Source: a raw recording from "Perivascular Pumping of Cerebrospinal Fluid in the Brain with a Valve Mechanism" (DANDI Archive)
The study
The authors image penetrating branches of the middle cerebral artery in living mice by two-photon microscopy, at two depths (0 and 100 µm), with air puffs to the whiskers. They ask how arterial wall motion could pump cerebrospinal fluid along the spaces around these vessels.

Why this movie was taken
It is one of many recordings made to study functional hyperemia, the blood-flow response to neural activity. Nobody chose it for what it shows, and it may be uneventful. The mouse is a male C57BL/6JRj, 80 days old. FITC dye in the blood makes vessel lumens bright, so their width reports diameter; the vessel wall and the fluid space around it are not labelled. The single grayscale panel shows the artery in cross-section (round profile near the centre) with other vessels around it. Depth is 100 µm according to the session name, though the file's stock description says 0 µm. Timing: baseline 0 to 30 s, air puffs 30 to 60 s (protocol timing), no stimulus 60 to 89 s. Each of the 178 frames averages 57 raw frames (0.5 s), so heartbeat pulsation is not resolved. Contrast is fixed; motion and bleaching are uncorrected. Comb-like edges are a scan artefact. Scale is not recorded, and the picture may be rotated or mirrored.

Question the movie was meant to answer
Does the diameter of the artery change around whisker stimulation, and if so, when and how?

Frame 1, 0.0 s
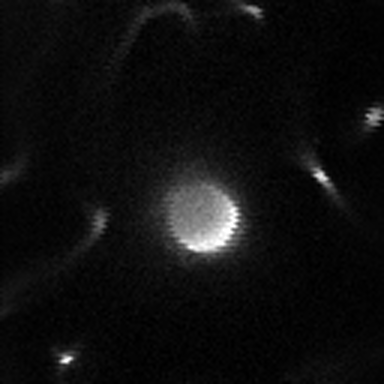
The penetrating arteriole is at rest, its lumen filled with flowing plasma and held at a diameter set by the tone of its smooth muscle. It branches from the middle cerebral artery and dives into the cortex to feed capillaries, and here it is cut across as a nearly round profile, much wider than the thin vessel segments around it, which are probably mostly capillaries. FITC marks only plasma, so the endothelium, the ring of smooth muscle, the perivascular fluid space and the astrocyte endfeet all lie unseen in the dark surround. The lumen is brighter along one side; red cells exclude dye and absorb light, so an uneven red-cell column could contribute, as could a tilted vessel or shadowing by a vessel above.

In other work, whisker stimulation activates barrel cortex neurons, which signal through nitric oxide, prostanoids and potassium to relax arteriolar muscle within a second or so. The artery then widens, and its wall should push on the surrounding fluid, which is why the authors care about it. The puffs, due at 30 s, test that response. Slow spontaneous vasomotion may also move the wall, so the coming baseline matters: one frame gives the starting width, not whether the vessel is steady or how much tone it holds in reserve.

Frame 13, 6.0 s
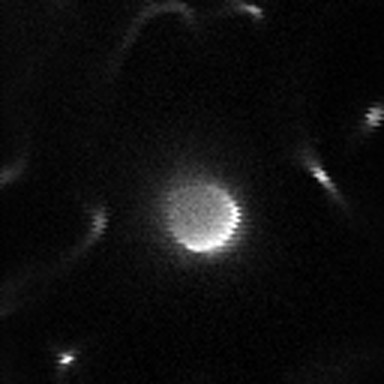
The arteriole keeps nearly the same diameter through these first six seconds of rest, but it does not stand quite still: its lumen creeps about 1 to 2% wider, mostly after 3 s, with the bright-side and dimmer walls both edging outward. That is too little to catch by eye, yet more than the roughly 0.5% flicker between neighbouring frames. Its smooth muscle is probably letting out a trace of tone around a near balance between wall tension and blood pressure. In other work, the resting diameter of cortical arterioles fluctuates at roughly 0.1 Hz (PMC11369082), so six seconds spans only part of a cycle, and a slow spontaneous swing could be starting here. The neighbouring small vessels keep their places, so the tissue has not moved enough to mimic a diameter change.

The bright side of the lumen persists although each frame averages half a second of flow. That rules out a passing cluster of red cells and favours a lasting cause, such as vessel tilt, shadowing from above or a steadily uneven red-cell stream.

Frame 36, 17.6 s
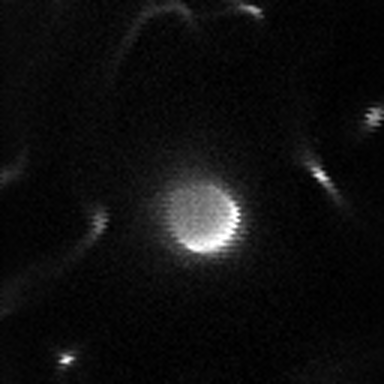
The arteriole makes one small, slow swing at rest: its lumen widens to about 2% above its baseline average near 9 s, then eases back to that average by about 16 to 18 s. The whole excursion is about 4% counted from the start of the recording, and nearly all borders take part, so the smooth muscle probably relaxed slightly and then regained tone. This is slower and smaller than a strong 0.1 Hz rhythm would be, and it sets the scale of spontaneous change against which any whisker response must be judged. It gives only a slight push to the perivascular fluid; heartbeat-driven motion is averaged out and cannot be judged.

Lumen brightness holds within a few percent, and the surrounding tissue does not brighten. The plasma dye is therefore not leaking detectably, as expected of an intact blood-brain barrier, though seconds are a short test. The neighbouring small vessels stay in place and in focus, so this is a usable reference for the puffs due at 30 s.

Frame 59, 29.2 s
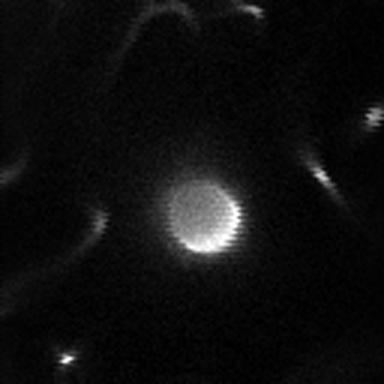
The arteriole stays within about 2% of its average resting diameter to the end of the baseline. After a shallow low near 22 s it widens by roughly 2.5% up to 29 s, mostly through its bright-side wall while the dimmer wall hardly moves. Because this slight widening is lopsided, a small shift or tilt could contribute; if it is a real gain, it precedes the puffs scheduled for 30 s and reflects spontaneous relaxation of the smooth muscle rather than whisker-evoked hyperemia.

With nearly 30 s of rest now seen, this artery shows only shallow swings spaced by some 20 s and no strong 0.1 Hz vasomotion. Its muscle is probably holding a steady partial contraction, though how far it can still relax is unknown. The small vessels nearby keep their positions and focus, so a later widening of the lumen well beyond this 2% range, with all borders moving outward, could be read as a genuine wall response.

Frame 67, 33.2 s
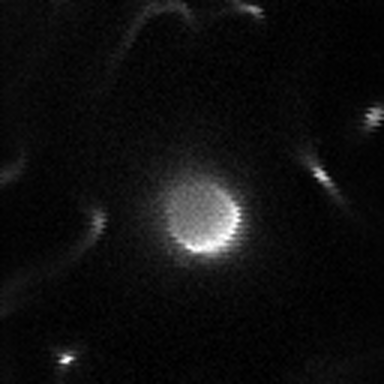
The arteriole is beginning to dilate. It first drops back to its average resting width at about 31 s, so the slight widening seen before 30 s did not simply continue; then, from about 32 s, its lumen grows through successive frames to about 3% above rest by 33.2 s. Every border moves outward, the dimmer side a little more than the bright side, which neither sideways motion nor a one-sided tilt would produce. The smooth muscle ring is probably starting to lose tone, and blood pressure stretches the wall.

The bright crescent thins and the lumen dims by several percent, while the nearest small vessel is carried outward, away from the artery. Both suggest that the widening artery is already displacing the tissue around it, although a small shift in depth could add to the dimming.

In other work, arterioles in activated barrel cortex usually begin to widen 1 to 2 s after stimulation starts (PMC11369082). An onset about 2 s after the puffs were due fits that timing; whether it grows beyond the resting range will decide.

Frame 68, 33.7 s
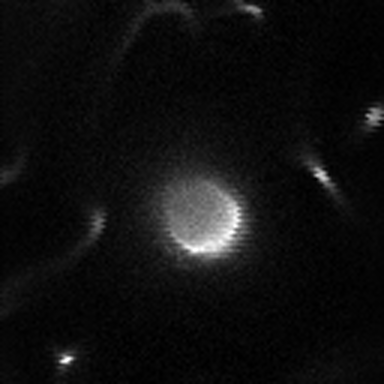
The arteriole is dilating fast: within this half second its lumen goes from about 3% to 6 or 7% above resting width, several times the flicker between frames and well beyond anything seen at rest. All borders move outward together, on the bright side and on the dimmer side, so the artery itself is growing rather than sliding. The bright crescent thins and dims as the lumen spreads, and the nearest small vessel moves farther from the artery.

The smooth muscle is probably relaxing as its calcium falls, letting blood pressure stretch the wall and press on the unlabelled perivascular fluid. In other work, muscle calcium drops a few hundred milliseconds before such a dilation (PMC11369082); nothing here reports calcium. A focus change alone would soften the edge without moving every border this far. Coming 3 to 4 s after the puffs were due, the steep rise fits a whisker-evoked response better than the shallow, slow swings of the baseline.

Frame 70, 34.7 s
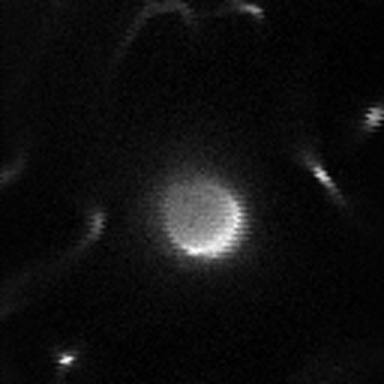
The arteriole reaches a clear peak of dilation: by about 34.5 s its lumen is some 8 to 10% wider than at rest, having gained most of that in about one second. Its bright-side wall, its lower border and its dimmer wall all lie farther out, so this is a true increase in diameter. The cross-section of the lumen, which goes with the square of the diameter, has grown by nearly a fifth.

The smooth muscle ring has probably relaxed around its whole circumference, and the wall must be pushing on the perivascular fluid. The nearest small vessel is carried outward by roughly half as much as the facing wall moves, while more distant vessels move much less; that is what a swelling artery in soft tissue should do. In other work on awake mice, brain tissue beside dilating arterioles moved 20 to 80% as far as the wall (PMC7441569). The lumen and one or two small vessels dim, so a small depth shift may add to the picture. At 4 to 5 s after the scheduled onset, the timing suits a whisker-evoked response, though one trial does not prove it.

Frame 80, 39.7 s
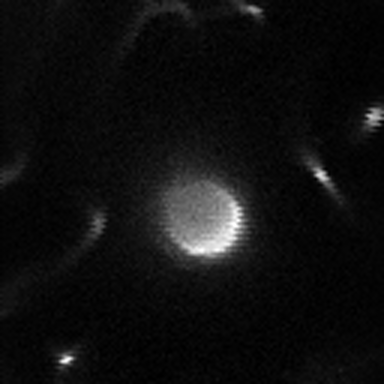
The arteriole stays dilated: over these five seconds it holds a plateau about 8 to 9% above rest until about 38.5 s, then eases to roughly 6 to 7% by 39.7 s. The slight inward movement is therefore only a partial return from a sustained dilation. The bright-side wall and lower border keep most of their outward gain, and the dimmer wall and upper border draw in a little more.

The puffs should still be running, and the smooth muscle is probably keeping most of its relaxation while regaining a little tone. In other work, arterioles given air puffs for 30 s dilate quickly, peak within the first 5 s, and then widen further if stimulation continues (PMC9780254); this artery shows the early peak, and so far no further widening.

The nearby small vessel stays displaced away from the artery, as it should while the wall is pushed out. At about 10 s into the scheduled stimulus, the perivascular fluid is probably being held in a narrowed space, with its main displacement already made during the rise.

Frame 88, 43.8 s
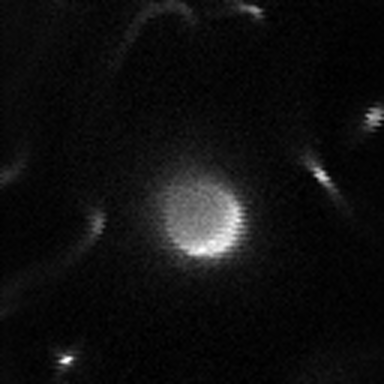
The arteriole widens a second time on top of its sustained dilation. It sinks to about 5 to 6% above rest near 41.7 s, then climbs back to about 7 to 9% by 43.8 s, close to its first peak. The lower border and the dimmer wall move outward, while the bright-side wall keeps the outward position it already had. The bright crescent thins again, as it did in the first dilation.

The smooth muscle is probably loosening again after a partial recovery of tone. The nearest small vessel, which had drifted back toward the artery during the dip, begins to move away again, so tissue displacement follows the diameter in both directions. That coupling makes a simple depth shift a poor explanation, although slow brightness changes in some small vessels show that one may also be present.

This second rise comes about nine seconds after the first. Renewed drive from the continuing puffs or vasomotion near 0.1 Hz superimposed on the response could produce it; two peaks cannot decide.

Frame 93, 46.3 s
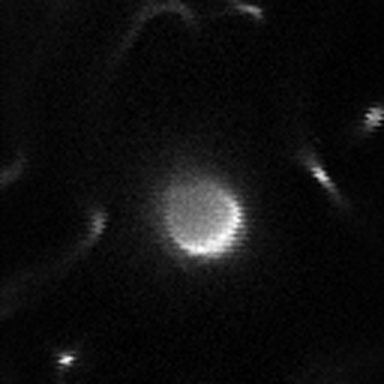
The arteriole crests and then narrows by about 2 to 3% of its diameter: it holds its second peak until about 44.5 s and falls to roughly 6% above rest by 46.3 s. The bright-side wall and lower border draw inward most, and the dimmer wall follows slightly, so the profile shrinks rather than slides. The smooth muscle is probably regaining some tone, but the artery remains clearly wider than at baseline.

The crescent and lumen brighten a little as the artery narrows, and the nearest small vessel moves back toward it. Fluid can probably return to part of the perivascular space as the wall withdraws.

About 16 s into the scheduled puffs, the artery is therefore carrying a sustained moderate dilation with a slow wave riding on it. The wave could be vasomotion uncovered or enhanced by the stimulus, or uneven drive from the puffs.

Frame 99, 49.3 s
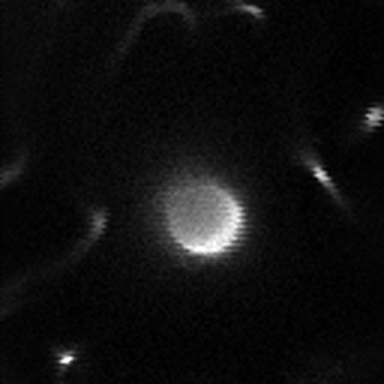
The arteriole settles at a lower but still dilated level: its lumen eases by about 1% over these three seconds and levels off some 4.5 to 5.5% above rest. The dimmer wall and lower border draw a little inward while the bright-side wall shifts marginally outward, so a slight displacement of the whole profile accompanies the narrowing.

The smooth muscle is probably regaining a little tone without returning to its resting contraction, although the puffs should still be running. The bright crescent broadens again and the nearest small vessel moves back toward the artery, both as they have done each time the artery narrowed. These linked changes favour a real diameter change over a shift in depth alone.

This low comes about five seconds after the second peak, as half a cycle of a rhythm near 0.1 Hz would. Some 19 s into the scheduled stimulus, about half of the peak dilation persists.

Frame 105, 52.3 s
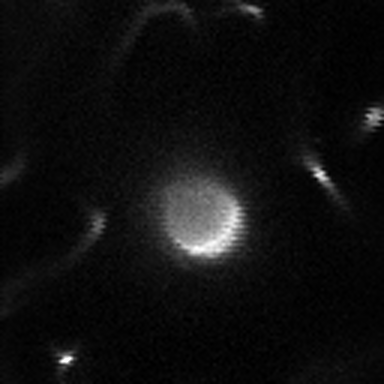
The arteriole starts to widen for a third time. It stays about 5% above rest until about 51 s, then gains 1 to 2% of its diameter by 52.3 s. The dimmer wall moves outward while the lower border also moves outward, and the bright-side wall roughly holds; opposite borders moving apart cannot come from sideways motion, so the diameter gain is probably real. It adds to a dilation that never fully reversed. The smooth muscle is probably losing a little tone again, letting blood pressure stretch the wall against the perivascular fluid.

The nearest small vessel moves away from the artery by about as much as in the two earlier peaks, whereas the more distant vessels barely move. That pattern suggests tissue pushed outward from the artery rather than a shift of the whole field.

The first two peaks were about nine seconds apart, and this rise begins on a similar schedule. It supports a slow rhythm near 0.1 Hz riding on the response, although stimulus-locked drive, such as entrainment or amplification of vasomotion, remains possible.

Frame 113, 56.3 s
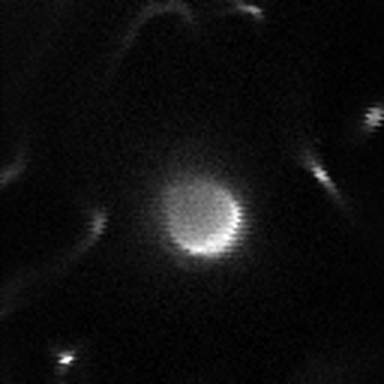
The arteriole completes its third wave: it peaks at about 7 to 9% above rest near 53.5 s, then narrows by some 2% to about 5.5 to 6% by 56.3 s. The dimmer wall draws inward most, the lower border less, and the bright-side wall hardly moves. The smooth muscle is probably regaining part of its tone after a brief loosening, while the artery as a whole stays dilated.

A narrowing was due at about this time if the waves recur every nine or ten seconds, and it came. The nearest small vessel moves back toward the artery and the bright crescent broadens, as in the earlier narrowings. The repeated link between diameter, tissue displacement and lumen brightness argues against edge blur as the main cause.

About 26 s into the scheduled puffs, the artery shows a moderate sustained dilation with repeated slow waves. Each wave should move a little perivascular fluid outward and back.

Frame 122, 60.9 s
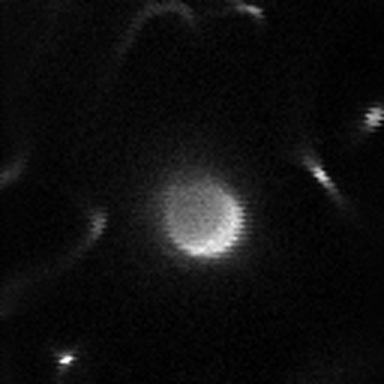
The arteriole widens again just as the puffs are due to end. It first narrows to its lowest width since the dilation began, about 4 to 5% above rest near 59.4 s, and then widens quickly: by 60.9 s its bright-side wall, lower border and dimmer wall have all moved outward and its edges suggest a width about 8% above rest, though a stricter brightness cut shows less. The smooth muscle is probably giving up tone again, letting pressure push the wall into the perivascular fluid.

This is the fourth rise, and it starts roughly nine seconds after the third, so it fits the slow rhythm riding on the response. It begins at about 59.5 to 60 s, too early to be a vascular reaction to the puffs stopping, since the artery took about two seconds to start responding to their beginning. The bright crescent broadens in outline and dims, and some faint small vessels become clearer, so a slight depth change could contribute.

Across the whole stimulus period the artery stayed 4 to 9% wider than at rest once it had dilated.

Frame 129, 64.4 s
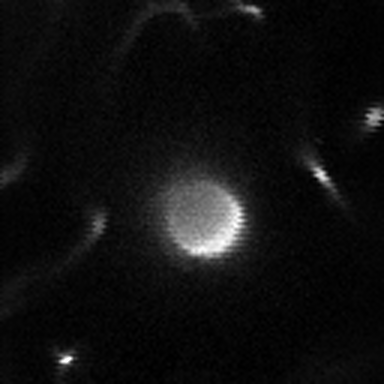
The arteriole reaches a peak as wide as any in the recording so far, about 8 to 11% above rest at roughly 62 s, and then narrows by some 2 to 3% to about 6 to 8% by 64.4 s. All borders were outward at the peak; on the way back the dimmer wall draws in most, and the bright-side and lower borders follow by less. The nearest small vessel, pushed farthest from the artery at the peak, moves back as the wall withdraws.

The smooth muscle is probably regaining tone, easing the wall's push on the perivascular fluid. The narrowing begins about 2 s after the puffs were due to end, as recovery from a whisker-evoked dilation would, and there is now a clear dilation to recover from. It also follows the falling half of the slow wave, so recovery and rhythm cannot yet be told apart.

A faint haze stays outside the retreating wall and the bright crescent sharpens, so a small depth change may add to the one-sided look. It is unlikely to explain the whole change, because opposite borders and the neighbouring vessel take part.

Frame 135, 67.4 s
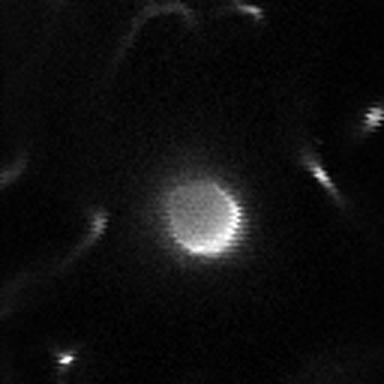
The arteriole keeps narrowing, from about 6 to 8% above rest to about 4.5% by 67.4 s. Its bright-side wall, lower border and dimmer wall all draw inward. Opposite borders approaching each other cannot come from sideways tissue motion, and a tilt would not move every border the same way. The nearest small vessel also moves slightly back toward the artery while the distant ones hold.

The smooth muscle ring is probably regaining tone, shortening against blood pressure and letting perivascular fluid move back toward the wall. The fall has been steady since about 62 s, starting some 2 s after the puffs were due to end, so recovery from the whisker-evoked dilation is the simplest reading. The artery is still wider than at baseline, so recovery is incomplete. Slow vasomotion could shape the decline; a new widening near 70 s would favour it.

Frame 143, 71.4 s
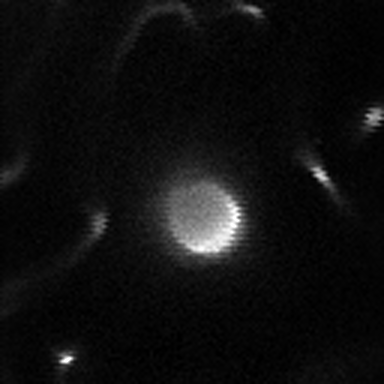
The arteriole goes on narrowing, more slowly: its lumen shrinks from about 4.5% to about 2.5% above rest over these four seconds. The lower border and dimmer wall draw inward and the bright-side wall follows slightly. The smooth muscle is probably still recovering tone, now at a decreasing rate, as a vessel approaching its resting balance with blood pressure would.

I said a new widening near 70 s would favour slow vasomotion, and none appears by 71.4 s. The waves that recurred about every nine seconds during the puffs have therefore not continued after them, which suggests they belonged to the stimulated state rather than to a free-running rhythm. The decline instead follows a smooth course, as recovery from a whisker-evoked dilation should. The nearest small vessel is nearly back at its starting place, and the lumen brightens toward its earlier level. Fluid probably continues to refill the perivascular space, but slowly.

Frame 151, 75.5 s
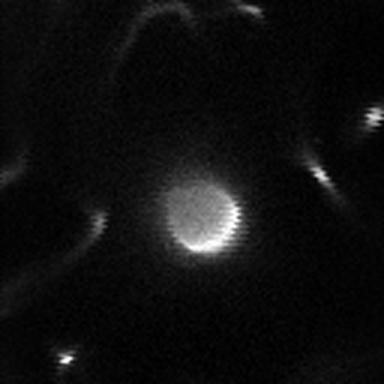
The arteriole is almost back to its resting diameter: its lumen loses about 1% more and lies about 1.5 to 2% above the baseline average by 75.5 s, at the upper edge of the range seen before the puffs. The bright-side wall and lower border draw slightly inward while the dimmer wall lies a touch farther out. That lopsided step may include a small sideways shift or tilt of the profile, but the overall trend is still a narrowing. The bright crescent thins and gathers toward the lower border, which fits a small depth change or an altered red-cell stream.

The smooth muscle has probably regained nearly all the tone it gave up. The recovery has taken about 13 s since the peak near 62 s, far slower than the one to two seconds of the first dilation, and no new wave has interrupted it. That further suggests a whisker-evoked dilation that ends after the puffs. Slow wall motion now moves little perivascular fluid.

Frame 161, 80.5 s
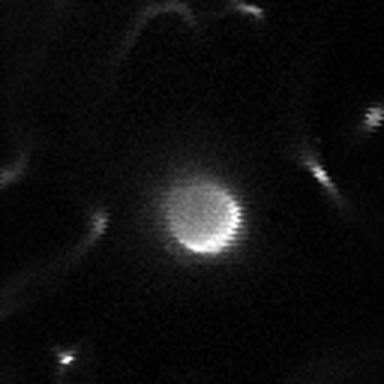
The arteriole has returned to its resting range: its diameter changes by no more than about 1% over these five seconds and ends about 1% above the baseline average. The bright-side wall and lower border hold or sit marginally outward, while the dimmer wall returns very slightly inward and looks softer. That undoes the small one-sided shift noted at 75.5 s, so it was more likely displacement, tilt or flicker than the start of a dilation.

The smooth muscle is therefore probably holding about the tone it had before the puffs. No wave has returned in the 18 s since the last peak, about two cycles of the nine-second rhythm seen during stimulation, which makes a free-running rhythm at that pace unlikely. A whisker-evoked dilation that recovered over roughly 15 s fits better. Some small vessels change brightness without moving, so small depth changes or varying red-cell traffic continue. Slow wall motion is probably displacing almost no perivascular fluid.

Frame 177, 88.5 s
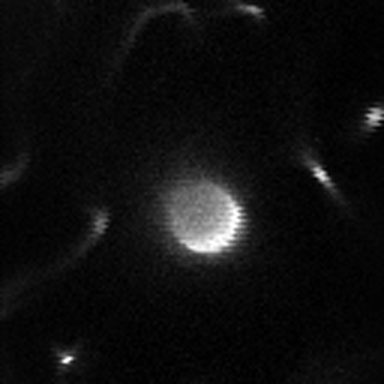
The arteriole ends the recording at about its resting diameter, touching the baseline average near 84 to 85 s and drifting to 1 to 2% above it by 88.5 s. That last drift comes from the bright-side wall alone, while the lower border stays in place and the dimmer wall draws slightly inward, so a small sideways or depth shift explains it better than a new dilation. The smooth muscle is probably holding much the same tone as before the puffs, and the nearest small vessel is back beside the artery near its starting place.

Across the whole movie, this artery shows a clear but moderate response. It dilated by 8 to 10% within about 5 s of the scheduled onset, stayed 4 to 9% wide with repeated slow waves, peaked again near 62 s, and recovered over about 15 s. The timing fits a whisker-evoked relaxation of the muscle, though one trial cannot exclude a spontaneous contribution. The wall probably displaced perivascular fluid chiefly during the first rise; heartbeat-driven motion remains untested.

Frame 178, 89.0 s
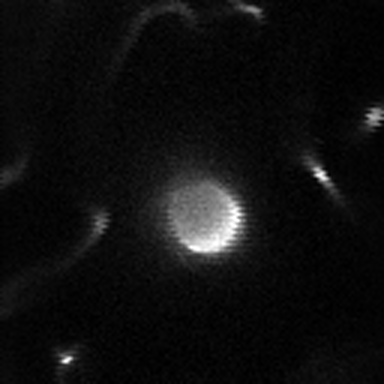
The arteriole does not visibly change its diameter in this last half second: the bright-side wall, the lower border and the softer dim wall all stay within the flicker between neighbouring frames. Its smooth muscle is therefore probably still holding the near-resting tone it regained after the puffs, although half a second is too short to show more than a fast change.

The bright crescent dims very slightly and the lumen flickers by a few percent, with no matching movement of the walls or of the nearest small vessel. Small changes in depth or in red-cell traffic would explain this better than wall motion would. The slight outward fringe noted at 88.5 s has not grown, so the recording ends without sign of a late dilation.

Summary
A penetrating arteriole carries blood into the cortex, and its smooth muscle sets its diameter against blood pressure. In other work, active neurons relax this muscle. The widening wall should then press on the surrounding fluid, which is unlabelled here.

At rest (0 to 30 s) the artery stayed within about 2% of its average width, with one shallow swing peaking near 9 s. From about 32 s, some 2 s after the puffs were due, it dilated on all sides and reached 8 to 10% above rest by 34.5 s. It then stayed 4 to 9% wide through the scheduled stimulus, with further peaks near 44 and 53.5 s. A fourth peak, 8 to 11% above rest, came near 62 s. The artery then narrowed smoothly and was back within its resting range by about 76 to 80 s. The nearest small vessel was pushed outward and came back in step with the artery, and plasma dye did not visibly leak.

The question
Yes, the artery's diameter changes around the stimulus. It begins to widen about 2 s after the scheduled onset, gains most of its 8 to 10% within the next two to three seconds, stays dilated with slow waves, and recovers over about 15 s after the peak near 62 s. Compare 30.2 s with 34.7 s for the dilation, 49.3 s for the partly dilated state, and 67.4 and 80.5 s for the return. All borders move outward together, which sideways motion cannot do, and blur or dimming alone would change the apparent width far less.

The timing fits a whisker-evoked response. Another recording from this mouse, apparently of the same artery, shows the same rise of about 10% between 33 and 35 s, which makes a spontaneous event unlikely as the cause of the first dilation. No marker reports neurons or muscle calcium, so the mechanism is inferred.

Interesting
1. The small vessel beside the dim wall moves away from the artery by roughly half as much as the facing wall moves, and it follows each of the four peaks; more distant vessels move far less. This suggests that the dilating artery displaces soft tissue. In other work, tissue beside dilating arterioles moved 20 to 80% as far as the wall (PMC7441569). Confidence is fairly high for the movement and moderate for the cause. Labelled perivascular fluid would show whether the fluid space narrows too.

2. The peaks near 34.5, 44, 53.5 and 62 s are eight to ten seconds apart and stop once the puffs are over. Vasomotion amplified by stimulation is one guess; uneven puffs or bouts of arousal are others. In the second recording the later peaks come near 46 and 60 s, so their spacing does not repeat exactly. The last rise begins at or just before the scheduled end in both recordings, so it is not simply a reaction to the puffs stopping. Repeated trials with the puff signal and body movement recorded would decide.

3. The lumen dims by 7 to 10% and its bright crescent thins when the artery widens, then both largely recover. A changed red-cell stream, shadowing by dilated vessels above or a small depth shift could cause this. Some small vessels brighten while others dim, which argues against uniform shadowing. Labelled red cells and depth stacks would separate these.

